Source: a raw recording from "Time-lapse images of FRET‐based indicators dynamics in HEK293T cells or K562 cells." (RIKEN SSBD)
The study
Clustered protocadherins are cell-surface adhesion proteins involved in neuronal self-recognition. Two separately transfected human HEK293T populations were mixed and imaged live 24 h later. One carries the FRET donor mTurquoise2 and the other the acceptor Venus, each in a protocadherin ectodomain. The collection compares original and optimized linkers, and matched and mismatched protocadherin pairs.

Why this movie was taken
It is one of several recordings of this pair. Donor cells express a chimera, mouse γB2 with EC2-EC3 from γA3, with mTurquoise2 in EC1; acceptor cells express γB2 with Venus in EC5. Both have optimized linkers and lack the intracellular domain. Top, cyan: donor (405 nm excitation). Bottom, yellow: acceptor excited directly at 515 nm, not a FRET channel. Both panels show the same 27.6 x 7.2 µm field in one confocal plane (60x). There are 60 frames, about 1.04 s apart, 0 to 61.5 s. Between frame 10 (9.3 s) and frame 11 (10.5 s), a 515 nm pulse was aimed at an undrawn 2.8 µm circle, about 44% from the left and 37% from the top of each panel. In this assay, donor brightening there would indicate FRET. Images are lightly smoothed and enlarged 3x, with fixed contrast per channel and no drift or fading correction; the brightest acceptor pixels saturate. Temperature is unknown.

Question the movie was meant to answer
Does donor signal at the targeted spot change after the acceptor-bleaching pulse, or not, for this protocadherin pair?

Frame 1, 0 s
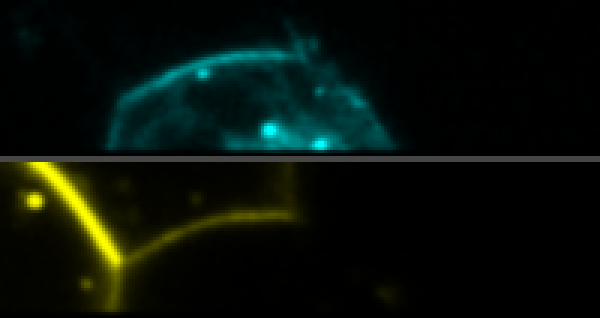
The Venus-γB2 cell and the mTurquoise2-chimera cell already share a contact, but whether their protocadherins are bound cannot be read from this frame. The donor cell forms a dome whose upper membrane follows the same arc as a Venus-labelled border. Past the arc's far end the donor edge looks ruffled and mostly lacks Venus, though a faint Venus patch overlaps its base, so it is only probably a free edge.

In structures of related protocadherins, including γB2, opposing EC1–EC4 regions bind antiparallel, EC1 facing EC4 and EC2 facing EC3 (PMC5106212). A bound pair could therefore bring EC1 mTurquoise2 near EC5 Venus. Here γA3 EC2-EC3 faces γB2 EC2-EC3. Those domains carry much of the specificity, while EC1/EC4, matched here, drives affinity (PMC5001838), so recognition should be weakened but some residual binding is conceivable. The pulse will destroy Venus on the shared arc near its far end; if Venus had been quenching donor there, mTurquoise2 should brighten.

Before bleaching, Venus is more than threefold weaker along this arc than along the border leading away from its other end. Venus puncta lie on both sides of that border, so it is probably between two acceptor cells, where matched γB2 could accumulate, though two labelled membranes or higher expression could also explain it. Donor protein outlines the shared membrane but also fills internal puncta and hazy, probably secretory or endosomal, compartments, so much of it is not available for trans binding.

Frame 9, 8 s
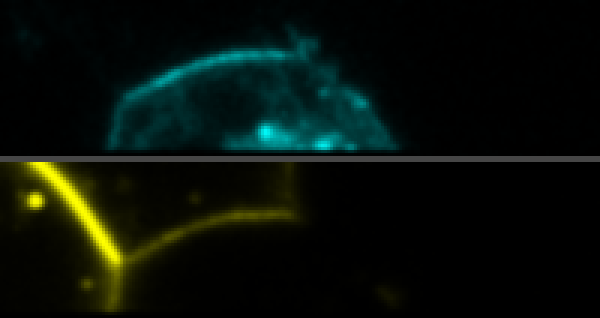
The contact holds its place before the pulse: mTurquoise2 and Venus keep the same course along the shared arc. Donor at the target flickers by only 1–2% with no trend, which gives a stable donor baseline. Venus there has already faded by about a tenth, as expected from repeated excitation. A steady contact cannot show whether the mismatched protocadherins are bound.

Inside the donor cell, traffic continues. A donor-filled punctum just beneath the contact jitters in place until about 5 s. By 7 s a similar spot lies roughly 1.2 µm along the membrane, away from the target, and by 8 s it is no longer distinct. If it is the same vesicle, it moved at about 0.6 µm/s, which suggests motor-driven transport. It may then have left the focal plane or fused with the membrane, but no spreading flash supports fusion. Such carriers could mimic a local donor change if they crossed the target after the pulse.

The donor cell's free edge also ruffles slightly, as expected for actin-driven protrusions, while the contact stays smooth.

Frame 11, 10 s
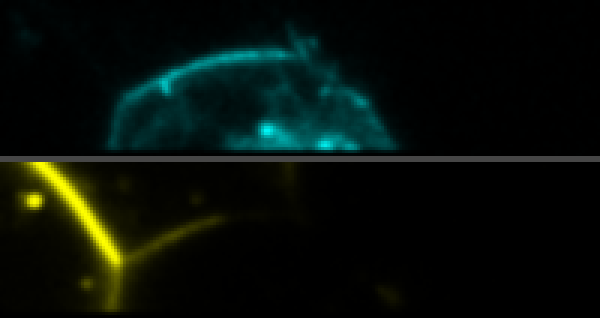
The pulse has destroyed about 90% of the Venus on the far stretch of the shared contact and dimmed the adjoining acceptor border, while most of the rest of the arc keeps its signal. The loss reaches about 0.8 µm beyond the aimed circle and grades back to normal over some 1.5 µm, so it is blurred by the beam's fringe, the optics or movement during the pulse. A faint Venus trace, 8–9% of the earlier signal, survives along the gap. The acceptor cell's membrane is probably still there, with its Venus dark.

mTurquoise2 on the facing donor membrane changes by only about 2–4%, hardly more than its earlier flicker. In two recordings of the matched γB2–γB2 pair, donor jumps at once by about 34% and 56% when a similar share of Venus is bleached. Far fewer donors were therefore detectably quenched here, as expected if the mismatched EC2-EC3 domains rarely bind. Weak FRET, or a few bound pairs among many unbound donors, could still go unseen.

Almost 5 µm from the target, a donor-rich spot on the contact becomes a short inward projection. It was already visible at 9 s, so the pulse did not cause it. It stands within about 0.3 µm of where the moving carrier was last seen at 7 s, so it may be that carrier docked and back in focus. No matching Venus projection appears; an endocytic tubule is also possible.

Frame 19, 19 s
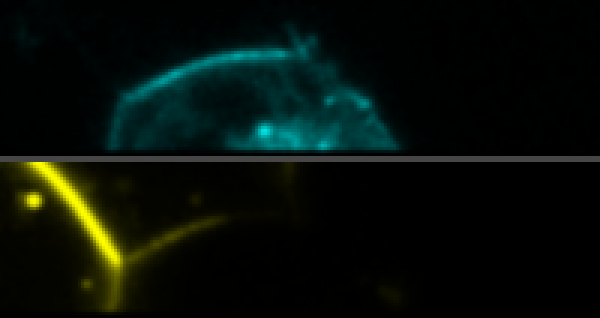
The bleached part of the contact stays dark, so over about 9 s almost no fluorescent Venus-γB2 has moved in from the rest of the arc. The trace along the gap has settled at about 10% of its earlier level, most of it already present straight after the pulse, and the gap's boundary has not measurably widened. Crowding, cis association or binding could hold the protein in place, but a weak refill does not tell these apart or show trans binding to the donor cell.

mTurquoise2 opposite the gap averages only about 2–3% above its baseline while its potential acceptor remains depleted. Unbleached stretches of the same membrane wander by as much or more, so this cannot be called FRET release; it leaves room for only a very weak one.

The donor cell's inward projection persists at 11 s but is gone by 13 s, leaving a smooth contact with a slight local excess of donor until about 15 s. It may have flattened into the membrane, pinched off or left the focal plane; no departing carrier is visible. Deeper, one donor-rich compartment dims by 14 s, probably by moving or changing shape out of plane. Near the far edge, a punctum slides about 0.4 µm deeper between 13 and 18 s, and an arched donor band linking it to the edge grows stronger.

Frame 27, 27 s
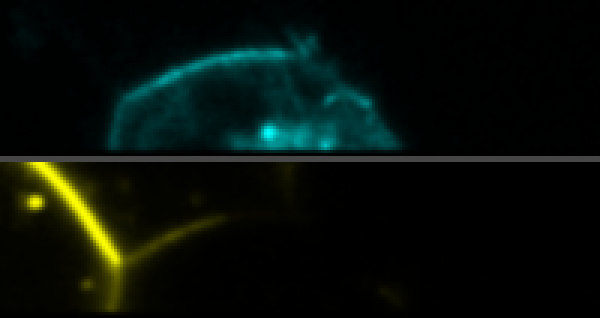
The Venus-γB2 cell still has not refilled the bleached stretch of contact about 17 s after the pulse; only the faint trace left by the pulse extends past the surviving arc, and the gap's boundary is as narrow as before. For comparison, LI-cadherin in HEK293 cells diffuses at about 0.12 µm²/s even inside cell contacts (PMC3478510). A freely mobile protein at that rate would have spread about 2 µm by now and blurred the boundary severalfold, so most of this Venus-γB2 is probably slowed or held. Acceptor-acceptor cis assembly, crowding or trans binding could each do this. The lack of an intracellular domain makes direct anchoring to the cytoskeleton less likely. mTurquoise2 facing the gap stays within about 3% of its baseline, so detectable FRET remains unsupported.

Near the donor cell's far edge, about 4 µm from the target, the punctum stays tied to the edge throughout by the arched, donor-rich band. The punctum itself lengthens toward the band from about 24 s, so the join looks smoother, but the band is not new. It could be a membrane fold or a tubule lying in the focal plane.

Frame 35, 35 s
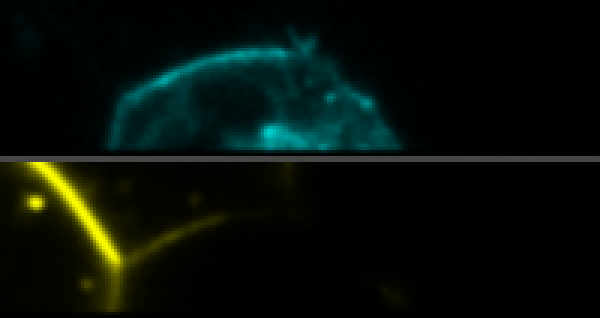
The contact still gives no sign of FRET release. About 25 s after the pulse, the mTurquoise2-chimera facing the gap lies within about 2–3% of its baseline, and the bleached Venus-γB2 has not been replaced. The faint Venus trace past the surviving arc is no brighter than straight after the pulse relative to that arc's own slow fading, so it is mainly protein that escaped bleaching, or blurred light, rather than new arrivals.

The donor cell's interior changes more. The arched band joining a punctum to the far edge persists until about 32 s, then weakens within 1–2 s, and by 34–35 s the punctum stands nearly alone, facing a bright spot on the edge that has been there all along. A tubule could be breaking, or a fold tilting out of focus; the punctum barely moves, so there is no sign of a carrier travelling away.

Deeper, the compact donor-rich spot blurs briefly at 30 s, recovers, and by 34–35 s broadens into a wedge-shaped mass, probably a secretory or endosomal compartment changing shape or shifting through the focal plane.

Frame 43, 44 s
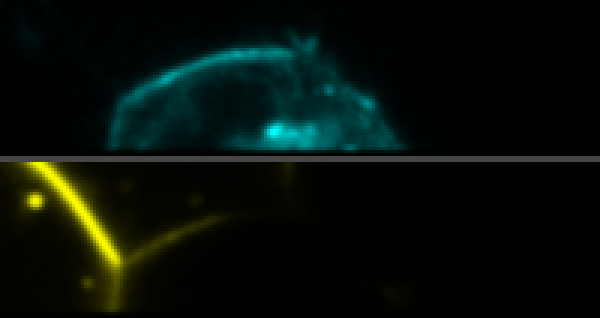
The contact still behaves as if few donors had been quenched. About 34 s after the pulse, the mTurquoise2-chimera facing the gap shows no rise above baseline, and the Venus-γB2 cell has not refilled it. The surviving arc fades slowly under imaging and the trace in the gap fades with it, so their ratio stays level: fading is not hiding a refill. Most Venus-γB2 there is probably exchanging very slowly.

Near the donor cell's far edge, the isolated punctum shifts about 0.4 µm toward the membrane by 39 s, is linked to it by a donor-rich band through 41 s, then separates again by 43 s. This return weakens my earlier idea of a breaking tubule; a flexing fold or tethered tubule passing through the focal plane fits better.

Deeper, the donor-rich spot sharpens again, so its earlier spreading was reversible, probably compartment movement or reshaping rather than loss of protein. Another punctum, lower in the cell, creeps about 0.4 µm inward from 39 to 43 s, then dims. None of this traffic reaches the target.

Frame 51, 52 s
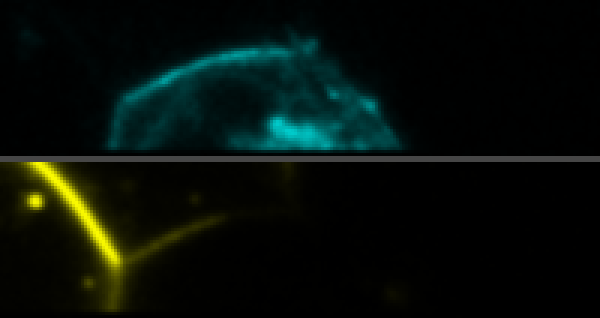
The contact still shows no FRET release about 42 s after the pulse. The mTurquoise2-chimera facing the bleached gap stays at or slightly below its earlier level, and the surviving Venus-γB2 arc still ends at the same place with the same narrow boundary. Most of that Venus-γB2 therefore remains slow to exchange, but this alone does not show that it is bound to the donor cell.

The donor cell's deep compartment changes shape for a second time. Its compact spot is brightest at 44–46 s, dims at 47 s as it shifts slightly toward the contact, but stays distinct until about 51 s. Donor signal next to it meanwhile strengthens, and by 52 s the two form one elongated, wedge-shaped mass. Total donor signal in this region does not fall, so this looks more like redistribution than loss, probably Golgi or endosomal membranes rearranging or shifting through the focal plane.

Near the far edge, the isolated punctum moves about 0.3 µm deeper between 45 and 47 s, then 0.2–0.3 µm toward the edge between 49 and 51 s. No clear band rejoins it to the membrane, so a lasting tether remains unproven.

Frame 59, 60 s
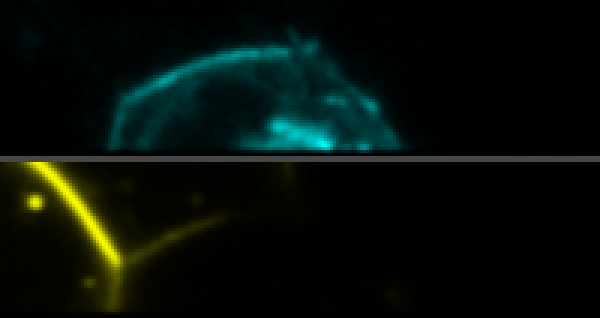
The contact reaches almost the end of the recording with no FRET release. About 50 s after the pulse, the mTurquoise2-chimera facing the gap has drifted about 4% below its starting level rather than above it, and Venus-γB2 still has not refilled the bleached stretch. The answer for this pair is no detectable donor brightening. That fits weak recognition between the mismatched EC2-EC3 domains, because in two matched γB2–γB2 recordings the donor is still far above baseline at this time. Rare binding, or binding with poor energy transfer, remains possible.

The donor cell keeps rearranging its internal membranes. In the deep compartment, donor signal is strongest at the end nearer the contact at 52–53 s, then builds at the opposite end from about 56 s and peaks there at 60 s, while the total stays nearly level. Protein may be redistributing within Golgi or endosomal membranes, or the compartment may be tilting through focus. Near the far edge, the round punctum sprouts a short extension from 56 s and becomes a bar by 59–60 s, probably a tubulating or dividing carrier, or two overlapping ones. It never clearly reaches the membrane.

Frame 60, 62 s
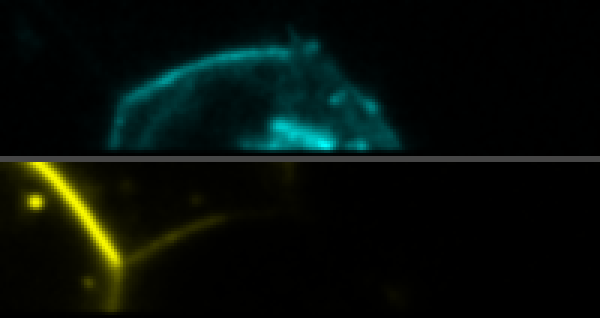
The donor cell's carrier near the far edge pivots in these last moments, while the contact does not change. At 60 s the carrier was a bar lying across the cytoplasm. By 62 s its inner end is nearly in place, but its outer end has swung about 0.3–0.4 µm, leaving a shorter, tilted rod still separate from the membrane. One short tubule turning on an anchored end, perhaps pulled along a microtubule, would explain this. Two neighbouring vesicles, one of them moving, remain possible, and nothing shows a completed division.

The deep compartment keeps its elongated form, with most donor still at the end farther from the contact.

The recording thus ends about 51 s after the pulse, with the Venus-γB2 gap unfilled at under a tenth of its original signal and mTurquoise2 opposite it slightly below its starting level. For this contact, the answer is no detectable FRET release, in contrast to the large, lasting rise in two matched γB2–γB2 recordings, and consistent with weak mismatched recognition. It does not prove that binding is absent, because a gain of a few percent would be lost in the donor's own drift.

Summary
Two HEK293T populations meet at a shared membrane: the mTurquoise2-chimera cell domes against a Venus-γB2 cell. If their ectodomains bound in trans, Venus could quench nearby donor, and destroying Venus should brighten mTurquoise2. The contact held its position from 0 to 9 s, with donor steady and Venus slowly fading. By 10 s the pulse had removed about 90% of the Venus from the last 3.5–4 µm of the arc, while the facing donor membrane stayed in place and changed by only 2–4%. Through 62 s the gap never refilled: the faint trace beyond the surviving arc was there straight after the pulse, and the gap's boundary barely widened. Donor opposite it drifted from about 3% above to 4% below its starting level.

The donor cell meanwhile kept trafficking the chimera. A carrier ran about 1.2 µm beneath the contact at 5–7 s; a short inward projection stood near where it was last seen from 9 s and was gone by 13 s. Near the free edge, a punctum was repeatedly linked to the membrane and separated from it, then became a pivoting rod by 62 s. The deep compartment, probably Golgi or endosomal, changed from a compact spot to an elongated mass, with most donor finally away from the contact.

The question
Donor does not detectably brighten at the target after the pulse, so this contact shows no FRET release. An early rise of about 3% is no larger than drift on unbleached parts of the same membrane. The same measurement gives immediate rises of about 34% and 56% in two matched γB2–γB2 recordings, which remain well above baseline at 60 s, and about 0–1% in two other recordings of this mismatched pair. The movie therefore excludes a matched-size response, but not a change of a few percent. Comparing 0 and 10 s shows Venus lost without matching donor brightening; 35, 52 and 62 s show no delayed rise while Venus remains depleted. The result fits poor mismatched EC2-EC3 recognition, but does not prove absence of binding, because the ratio of acceptor to donor at each contact is unknown and low Venus would also reduce FRET. More cells, matched for expression, would settle this.

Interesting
1. *Venus-γB2 exchanges very slowly.* The gap stayed at about a tenth of its original signal for 51 s, and its boundary widened so little that most of the protein moves more slowly than about 0.003 µm²/s. LI-cadherin in HEK293 contacts moves at about 0.12 µm²/s (PMC3478510). Refill is also slow in two matched and two other mismatched recordings, so it is not a sign of trans binding to the donor. Cis assembly, crowding or binding could explain it. I am sure of the weak refill, unsure of the cause. Test by comparing FRAP at this contact, at free membrane and with cis-interface mutants.

2. *Venus-γB2 is much stronger on the neighbouring border.* From 0 s it is more than threefold above Venus on the donor contact. If both neighbours express γB2, as Venus puncta on both sides suggest, matched binding may concentrate it there. The difference is certain, the cause only plausible: two labelled membranes or unequal expression could contribute. Test with a membrane dye, expression-matched cells and binding-deficient γB2.

3. *Chimera-rich membranes keep remodelling.* The edge carrier and deep compartment changed shape repeatedly, suggesting active sorting or tubulation. I am confident of the changes, but not of compartment identity or of true reshaping rather than focal shifts. Test with fast 3D imaging, Golgi and endosome markers, and microtubule disruption.

